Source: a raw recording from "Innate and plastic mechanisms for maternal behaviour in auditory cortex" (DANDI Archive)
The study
Isolated mouse pups emit ultrasonic distress calls, and virgin females can come to retrieve pups while co-housed with a mother and litter. The authors image calcium in excitatory or inhibitory neurons of the auditory cortex of female mice during tones, recorded pup calls and calls changed in tempo, to ask how much call sensitivity is innate and how experience and oxytocin shape it.

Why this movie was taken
It is one of many recordings made before, during and after co-housing, so that responses can be compared across stages. This female C57BL/6 mouse is a pup-naive virgin at baseline. Prototypical calls (those with the most common interval between syllables; 71b, j6a and 61f in the session name) were played, but sound times are not stored. In vivo two-photon imaging; one grey panel shows a calcium indicator (type not recorded) in inhibitory neurons, brighter as calcium rises with firing. The clip covers 59.14 s, 232 frames about 0.26 s apart, from raw frames 198-431 of 1220. Three-frame (0.8 s) running mean and slight smoothing blur fast changes; contrast is fixed, gamma 0.85. Motion and bleaching are uncorrected. Scale not recorded; the picture may be rotated or mirrored. The excerpt was not chosen for its content and may be uneventful.

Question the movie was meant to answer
Do inhibitory neurons in the auditory cortex of a pup-naive female change their calcium signal while prototypical pup calls are played, and if so, which cells and how?

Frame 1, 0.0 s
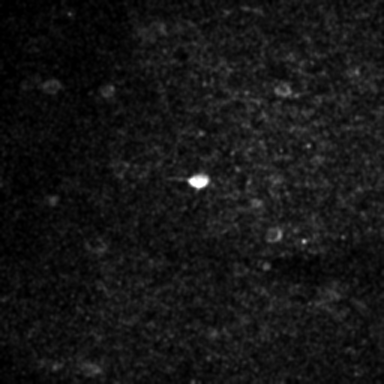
The tissue is the auditory cortex of a living, pup-naive virgin female mouse, and only its inhibitory neurons carry the calcium indicator; the far more numerous excitatory cells are unlabelled and make up much of the dark space between them. In auditory cortex generally, thalamic and local excitatory input drives interneurons, whose GABA release limits how strongly and for how long their neighbours fire. Spikes open voltage-gated calcium channels, so indicator fluorescence rises with firing and decays over roughly a second. The experiment asks whether prototypical pup calls already engage this inhibition before maternal experience.

At this moment most labelled cells look to be at low calcium. Several somata show as faint rings with dark centres, as expected when indicator fills the cytoplasm and is kept out of the nucleus, and fine processes and puncta between them are probably dendrites and axons of labelled cells. One neuron near the middle is saturated through its whole soma and into a thin process. It may be firing strongly, but it could equally be overfilled with indicator or unhealthy, with indicator in its nucleus; a single frame cannot separate these. Whether it fades or stays fixed will help decide, and its clipped signal could hide further rises.

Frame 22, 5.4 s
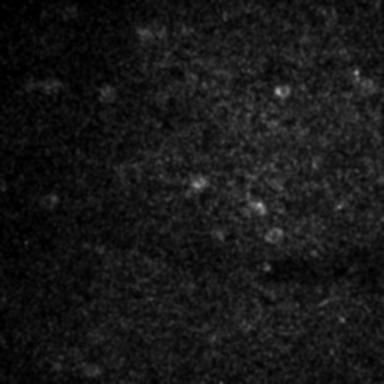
The brightest interneuron has lost most of its signal, but only part of that loss can be read as falling calcium. Its soma stayed clipped until about 2.6 s and was dimmer at 3.6 and 4.6 s while most of its surroundings looked much the same, which fits calcium being pumped out as firing slows, although slight drift in depth could do this too. Once unclipped, the soma shows a cup around a dimmer notch at one edge (3.3 to 4.6 s), probably a partly excluded nucleus, which leans against indicator filling the nucleus. By 5.4 s it had dropped abruptly to a faint, blurred patch without its thin process.

In that same step, the neuron just beside it and the ring-shaped cell further toward the edge brightened, while other somata blurred and many puncta and processes were replaced by different ones. Calcium does not rearrange neurites, so the brain probably moved in depth, perhaps as the animal moved, exposing a different slice of these cells. The surrounding labelled neuropil also brightened by about a quarter, so the two brighter neurons may be firing too, but one frame cannot show it. No call response can be assigned.

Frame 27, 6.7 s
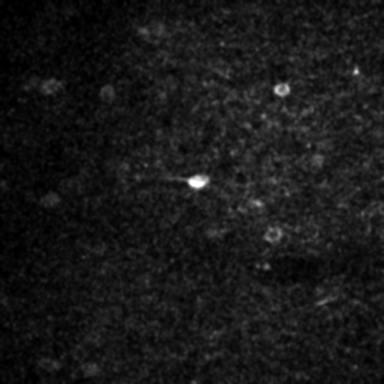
The brain is probably settling back toward its earlier depth, so the bright interneuron's recovery is mostly its soma re-entering the imaged slice rather than a burst of firing. Its soma climbs from a faint patch to clipping over about 1.3 s and its lateral process returns. A second, thinner process, probably a dendrite, appears beneath it at 5.6 to 6.1 s and then fades while the soma keeps brightening; rising calcium alone would not erase it, but passing through successive depths would. The neighbouring neuron dims over the same period, and puncta are again exchanged.

The small ring-shaped neuron toward the edge behaves differently and probably gains calcium. It roughly doubles between 5.1 and 5.9 s, then holds that level to 6.7 s while the slice is still changing, and it keeps its nucleus dark. It was already a recognisable ring in the first seconds at less than half this brightness, so refocusing alone is a doubtful explanation, although its rim has also sharpened. The labelled neuropil as a whole is about a third brighter than at 4.4 s, which could be calcium in many interneuron processes or a brighter slice. The ring-shaped cell nearer the dark patch brightens modestly, only at the end. No call response can be assigned.

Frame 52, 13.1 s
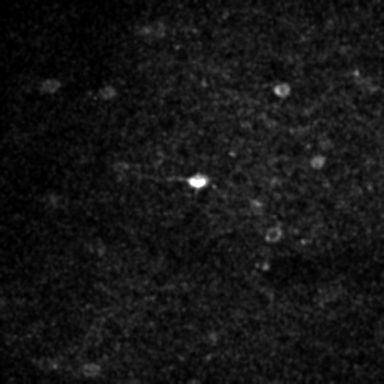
The small ring-shaped neuron probably fires a sustained bout, the largest signal so far. It climbs from its already raised level, dips at about 8.2 s, reaches roughly four times its level of the first five seconds between 9.7 and 10.5 s, then loses most of this by 11.8 s and is still about twice that early level at 13.1 s. The size, the several seconds of elevation and a fall lasting one to two seconds fit repeated spiking followed by calcium clearance. Part of the soma clips at the peak, so its nucleus looks filled and the true rise could be larger. Depth also contributes: at 9.7 s the bright interneuron dims and the ring-shaped cell nearer the dark patch blurs. Both have largely recovered by 11.0 s while this neuron stays bright.

A rounded soma lying to the side, between the two ring-shaped neurons, is a second candidate. It brightens with the ring neuron at about 7.4 s and again at 9.7 to 10.2 s, dims with it between, and rises a third time from 12.3 to 13.1 s, when the ring neuron gains only a little. The two could share excitatory drive, or their slices could change together. The bright interneuron's dips and returns still look like focus. Without sound times, none of this can be tied to a call.

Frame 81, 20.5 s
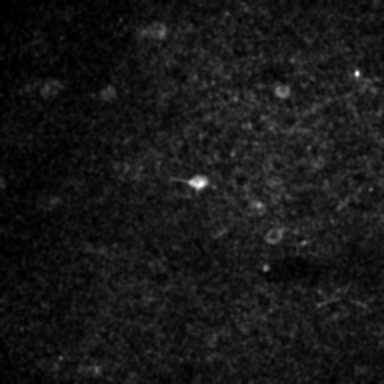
Two interneurons on the same side of the bright cell probably end a rise in calcium. The rounded soma without a clear dark nucleus and the ring-shaped neuron above it both dim, the first mostly between 13.3 and 14.3 s and the second by about 14.8 s. The bright cell is still partly clipped then, and the ring-shaped neuron nearer the dark patch hardly changes, so a large focus shift is less likely than before, and the pace fits calcium clearance after spiking. The rounded soma stays faint to 20.5 s, however, so it may instead have left the imaged slice.

A different interneuron, a soma at the opposite edge, then brightens on its own from about 13.5 to 15.6 s, to about one and a half times its earlier level, and fades by 17 s. It may have fired briefly, although its outline changes too and a weaker return near 18.5 s looks like focus.

The bright interneuron's swings look like depth. It loses over a third of its signal by 16.5 s, showing its notch, recovers by 18.5 s, and falls to about half at 20.0 s before climbing again. By 20.5 s new thin neurites, probably dendrites or axons, have come into view beyond the dark patch, a distant soma is better defined, and the soma at the opposite edge has blurred. Most interneurons show no shared rise, and a call response remains unproven.

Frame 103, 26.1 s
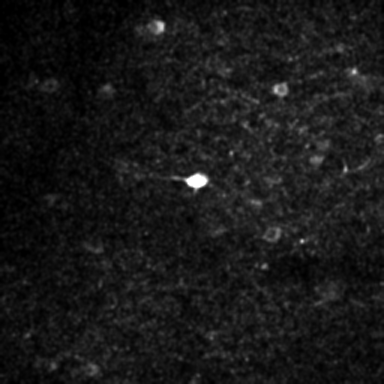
Several interneurons brighten together at the end of this interval, the first candidate for a shared calcium rise, but a new depth shift probably explains much of it. Between 25.1 and 26.1 s, the ring-shaped neuron farther from the dark patch brightens, two small somata toward the side become clearer, and curved neurites appear beside them. In the same step, the neurites beyond the dark patch fade into a diffuse, soma-like patch, so a different slice is in view. The ring-shaped neuron nearer the dark patch hardly changes.

The strongest calcium candidate is the distant soma near the upper edge: it is already brighter at 25.1 s and brighter still at 26.1 s, mainly on one side, as further spikes or refocusing could produce. Whether it fades while the neurites stay in view will help separate these.

The bright interneuron is clipped again by 21.5 s, which rules out bleaching as the main cause of its dimming at 20.5 s. No call response can be assigned.

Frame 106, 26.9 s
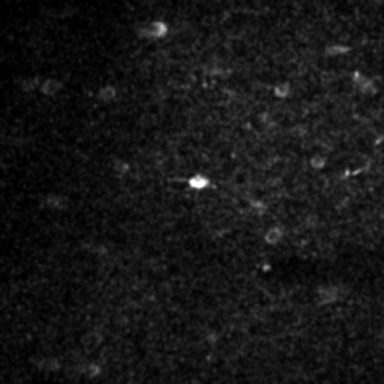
The shared brightening at 26.1 s now looks even more like brain movement than a synchronous calcium rise, because the imaged slice keeps moving through these interneurons. Labelled structures shift together slightly sideways. The fine neurites around the ring-shaped neuron farther from the dark patch fade, an elongated profile, perhaps a dendrite or grazed soma, appears beyond it from 26.4 s, and one of the two small side somata becomes ring-like while its partner fades. The ring-shaped neuron itself dims into a crescent; some calcium clearance is possible, but its uneven rim favours a different slice.

The distant upper soma stays bright but becomes a crescent around a darker centre, probably its nucleus. Since it has not faded while the side neurites remain, the proposed test does not yet confirm a calcium transient.

The bright interneuron shrinks, and its dimmer notch returns by 26.6 s at the same edge as before. A fixed position fits a partly excluded nucleus, which would weaken the idea of indicator filling it, better than a chance graze of the cell's edge. No call response can be assigned.

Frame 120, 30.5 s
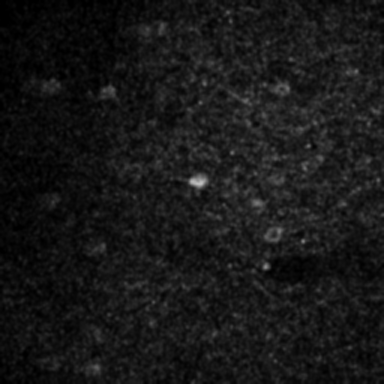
The imaged slice is probably still sliding through these interneurons, now more slowly, so most of the fading reflects cells leaving focus rather than a shared fall in firing. The side neurites and the elongated profile are nearly gone by 27.4 s and the small ring-like side soma by 28.2 s, while a different thin, straight neurite appears above the bright cell by 30.0 s. The ring-shaped neuron nearer the dark patch stays bright, so there is no general loss of signal.

The distant upper soma holds its brightness until about 28 s, then loses about three quarters of it by 29.7 s, a pace that fits calcium clearance after spiking. It outlasts the side neurites by nearly a second, so their disappearance alone does not explain its fall, but it ends as two pale patches, which favours a changing slice. The two causes remain unseparated.

The bright interneuron dims from about 28.5 s to roughly half by 29.7 s and is no longer broadly clipped. It becomes a clear cup around the notch, which further supports a partly excluded nucleus and makes indicator filling of the nucleus less likely. No call response can be assigned.

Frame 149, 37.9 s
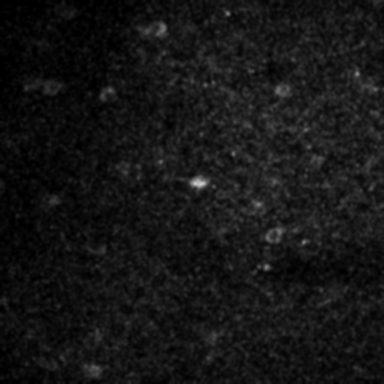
The imaged slice probably rocks through these interneurons, so the bright cell's repeated changes look more like refocusing than separate bouts of spiking. It recovers by 33.0 s, dims at 34.3 s, is strongest and broadest at 36.6 s, then flattens and dims by 37.9 s. At both dim points the ring-shaped neuron farther from the dark patch looks more filled in, whereas at 35.3 s its dark nucleus is clear, as sections at different depths would give. The straight neurite is gone by 31.7 s, and a fine one near that ring at 36.6 s has gone by 37.9 s. Some calcium rise in the bright cell remains possible.

The distant upper soma brightens between 36.6 and 37.9 s. Its returning crescent favours re-entry into focus, yet it did not brighten at 34.3 s, so new spiking cannot be excluded. The ring-shaped neuron nearer the dark patch stays steady. Inhibitory neurons show no clear shared rise, and no call response can be assigned.

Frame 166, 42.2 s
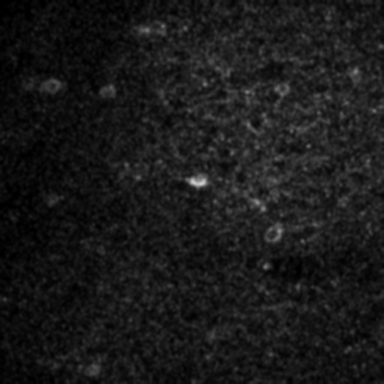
The brain probably moves in depth again, then reaches a depth, or a still enough moment, where the labelled neuropil comes into view. The bright interneuron is dimmest at 39.4 s and the ring-shaped neuron nearer the dark patch blurs, faintest at about 39.9 s. By about 40.7 s that ring is restored while the bright cell regains only its earlier dim level, so paired refocusing fits better than a shared pause in firing. Fine neurites then emerge between 41.5 and 42.2 s around the ring-shaped neuron farther from the dark patch, with dark gaps that are probably unlabelled cell bodies or vessels. The neuropil brightens overall by about a quarter, so a calcium rise in many interneuron processes could contribute, but distinct fibres favour sharper focus.

A ring-shaped soma on the opposite side of the field brightens with the neuropil. Almost lost at about 40 s, it is well above its 38.9 s level by 42.2 s, with its nucleus dark. It may be gaining calcium, yet its near-disappearance first suggests that it left and re-entered focus.

The bright interneuron keeps its cup shape around the dimmer notch throughout this dim stretch, again weakening the case for indicator filling its nucleus. The distant upper soma fades by 39.4 s, as calcium clearance could produce, but it ends as two patches again, favouring a different slice. No call response can be assigned.

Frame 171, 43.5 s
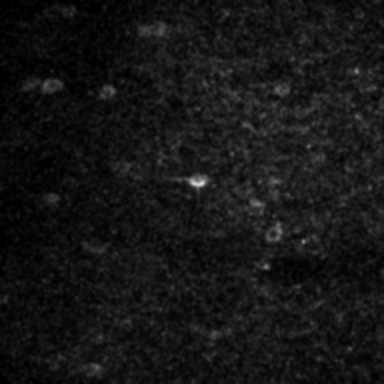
The imaged slice probably moves on through the interneurons, so the neuropil fades mainly by leaving focus. The ring-shaped soma on the opposite side of the field peaks at about 42.8 s, at roughly twice its 38.9 s level, and has lost much of this by 43.5 s, just after the neuropil peaks at 42.5 s and falls back. That could be a brief rise in calcium shared by many interneurons, but the neurite pattern resembles the one near 12 s, when both were also brighter, so a revisited depth is the simpler reading.

Fine neurites around the ring-shaped neuron farther from the dark patch thin out from about 42.8 s, and a curved one beside a dark gap shrinks to a short stub by 43.3 s. Other structures appear meanwhile: the bright interneuron's lateral process lengthens from 43.0 s, a faint process emerges beneath it by 43.5 s, and a pale ring on the opposite side flattens into a crescent. The lower process lies where one appeared at 5.6 to 6.1 s.

The bright interneuron keeps its cup shape around a dimmer notch. The ring-shaped neuron nearer the dark patch changes little, and the distant upper soma remains two blurred patches. No shared rise separable from movement is evident, and no call response can be assigned.

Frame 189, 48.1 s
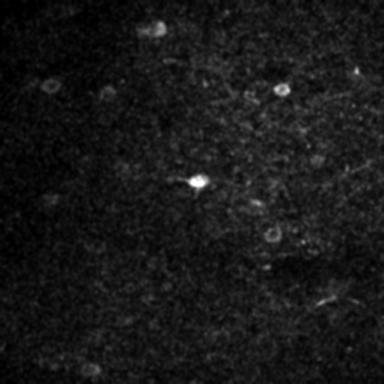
The rounded soma lying between the two ring-shaped neurons, the one that faded after 13.1 s, probably fires a brief bout. It more than triples between 45.3 and 46.1 s and is nearly back by 47.1 s, a brief rise and fall that fits calcium entry and clearance, although the time averaging hides which was faster. The bright interneuron also fills out at 45.8 s, so movement may contribute, but when it fills out again at 48.1 s the rounded soma does not brighten, so a simple return to focus is not enough. The ring-shaped neuron nearer the dark patch and the ring-shaped soma on the opposite side also brighten at about 46.3 s, by a third to a half. This small common rise could be shared activity or a shared change of slice.

From about 47.6 s the ring-shaped neuron farther from the dark patch brightens sharply, to almost three times its earlier level by 48.1 s, keeping its nucleus dark. Spiking is likely, yet neurites emerge around it and beyond the dark patch, and two distant somata become thinner rings, so the slice has moved too; its decay will be informative. The rounded soma does not follow it this time, so the two cells are not always active together. The distant upper soma brightens more gradually, on one side. No call response can be assigned.

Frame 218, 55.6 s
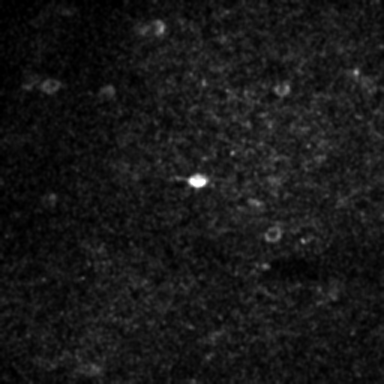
The ring-shaped interneuron farther from the dark patch makes a good case for a short bout of spiking. It peaks at 48.6 s at more than three times its earlier level, loses about three quarters of the rise within 1.1 s, and has a weak tail lasting to about 52.5 s, keeping its dark nucleus for most of the fall. The bright interneuron stays clipped through 50.7 s and fine neurites remain in view nearby, so the decay fits calcium clearance better than simple loss of focus. Some movement remains, because the neurites beyond the dark patch dissolve into a diffuse patch by 49.4 s.

The small flattened neuron between the bright cell and the ring nearer the dark patch brightens from 52.2 to about 53 s and has faded by 53.8 s. It is the same neighbour that brightened at 5.4 s as the brain shifted, so a change of slice is at least as likely as firing. The rounded soma that flared at about 46 s stays faint here. The bright cell's dips at 51.7 and 54.3 s and the distant upper soma's fading and returning crescent still look like depth changes.

The ring neuron and the rounded soma were active separately this time, although they rose together between 7 and 10 s. The ring nearer the dark patch shows no sustained rise, and no link to calls can be tested.

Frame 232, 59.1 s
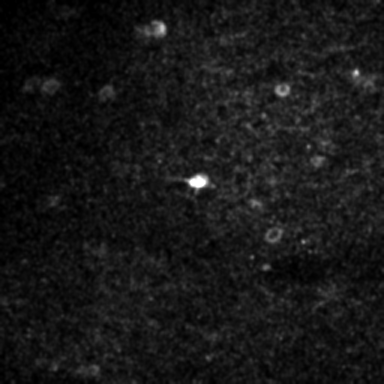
The imaged slice probably moves once more through these interneurons, and the ring-shaped neuron farther from the dark patch and the rounded soma may also gain calcium at the end. The bright interneuron dims and shows its notch at 56.1 to 56.8 s, then fills out by 57.3 s as its lower process returns. A long, wavy neurite, probably an axon or dendrite, appears in the same step near that ring, and a pale soma emerges below it. Firing alone would not reveal all these together.

The ring neuron rises a little at 57.3 s and then again to a peak at about 58.9 s, roughly twice its level at 58.1 s, after the neurite has begun to fade; the rounded soma rises at the same two moments. Spiking is possible, but the ring's rim also closes from a cup into a full ring, and the clip ends before decay can be followed. The neurite pattern at about 57.6 s resembles those at 7.4 and 26.1 s, yet the ring neuron was about twice and one and a half times as bright then, so its signal is not set by depth alone.

The distant upper soma fills in while a side ring loses its dark centre, as different sections would give. Over the clip, a few cells remain candidates for firing, but call responses cannot be tested without sound times.

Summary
Auditory cortical interneurons are normally driven by thalamic and local excitation and release GABA, which limits their neighbours' firing; their indicator brightens as spikes admit calcium. In this pup-naive female, a few interneurons probably fired against a mostly quiet population. The ring-shaped neuron farther from the dark patch gave the largest event, raised from about 5.5 to 12 s with a peak near 10 s at about four times its early level, then a sharp bout at 48.6 s and smaller rises at 26.1 and 58.9 s. The rounded soma between the two ring-shaped neurons rose at 7.4, 10, 13.1, 26.6 and 46.1 s. The two often brightened together (correlation 0.60 over the clip), but the flares at 46.1 and 48.6 s were separate. The ring-shaped neuron nearer the dark patch showed only small, brief rises.

Brain movement probably caused much of the rest, since neurites appeared and vanished with soma changes (5.4, 26.1-30, 41.5-43.5 and 57.3 s). The bright cell's swings, the flattened neighbour's rises at 5.4 and 53 s and the opposite ring soma's peak at 42.8 s fit this reading. When similar neurite patterns returned, however, the ring neuron and rounded soma could differ two- to fourfold in brightness, so depth alone is unlikely to explain them.

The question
This movie does not answer whether calls change inhibitory activity, because sound times are missing. It does suggest that calcium changed in at least two interneurons: the ring-shaped neuron (5.5-12 s and 48.6 s) and the rounded soma (13.1 and 46.1 s), though changing depth contributes to the size of each event. The neuropil as a whole also brightened at times, for example at 5.9, 42.5 and 48.6 s, but each time the slice shifted as well, so a shared rise separable from movement is not shown. The bright cell's clipping could hide rises, and weak, brief or suppressive responses could be missed. This is not evidence that naive inhibitory neurons ignore calls.

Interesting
1. The ring neuron and the rounded soma co-vary, and in another baseline recording of the same field they do so again (correlation 0.72). They may share input or belong to the same interneuron class. Moderate-to-low confidence, because nearby cells also share depth changes. Volumetric imaging with a calcium-independent marker, then subtype labelling, would test it. The distant upper soma follows its own slow course, about three times brighter at 26.4 and 59.1 s than at 9.7 s.

2. The brightest interneuron shows a cup around a dimmer notch, at the same edge, whenever it is dim enough not to clip (from 3.3 s onward). This is probably a partly excluded nucleus, so the cell may be strongly expressing or highly active. Nucleus-filled GCaMP neurons elsewhere respond abnormally (PMC9699699), so the distinction matters. Moderate confidence. A z-stack at lower gain, with a nuclear marker and targeted electrical recording, would test it.

3. The repeated depth shifts may accompany body movement or arousal. In other cortical imaging, movement shifts focus by microns and alters apparent signals (PMC7318612), while running and arousal also change auditory cortical firing, differently in different cells (PMC6751373, PMC10216262). Any link here is a guess. Synchronised video, pupil and sound records, with motion correction, could separate movement, state and call effects.

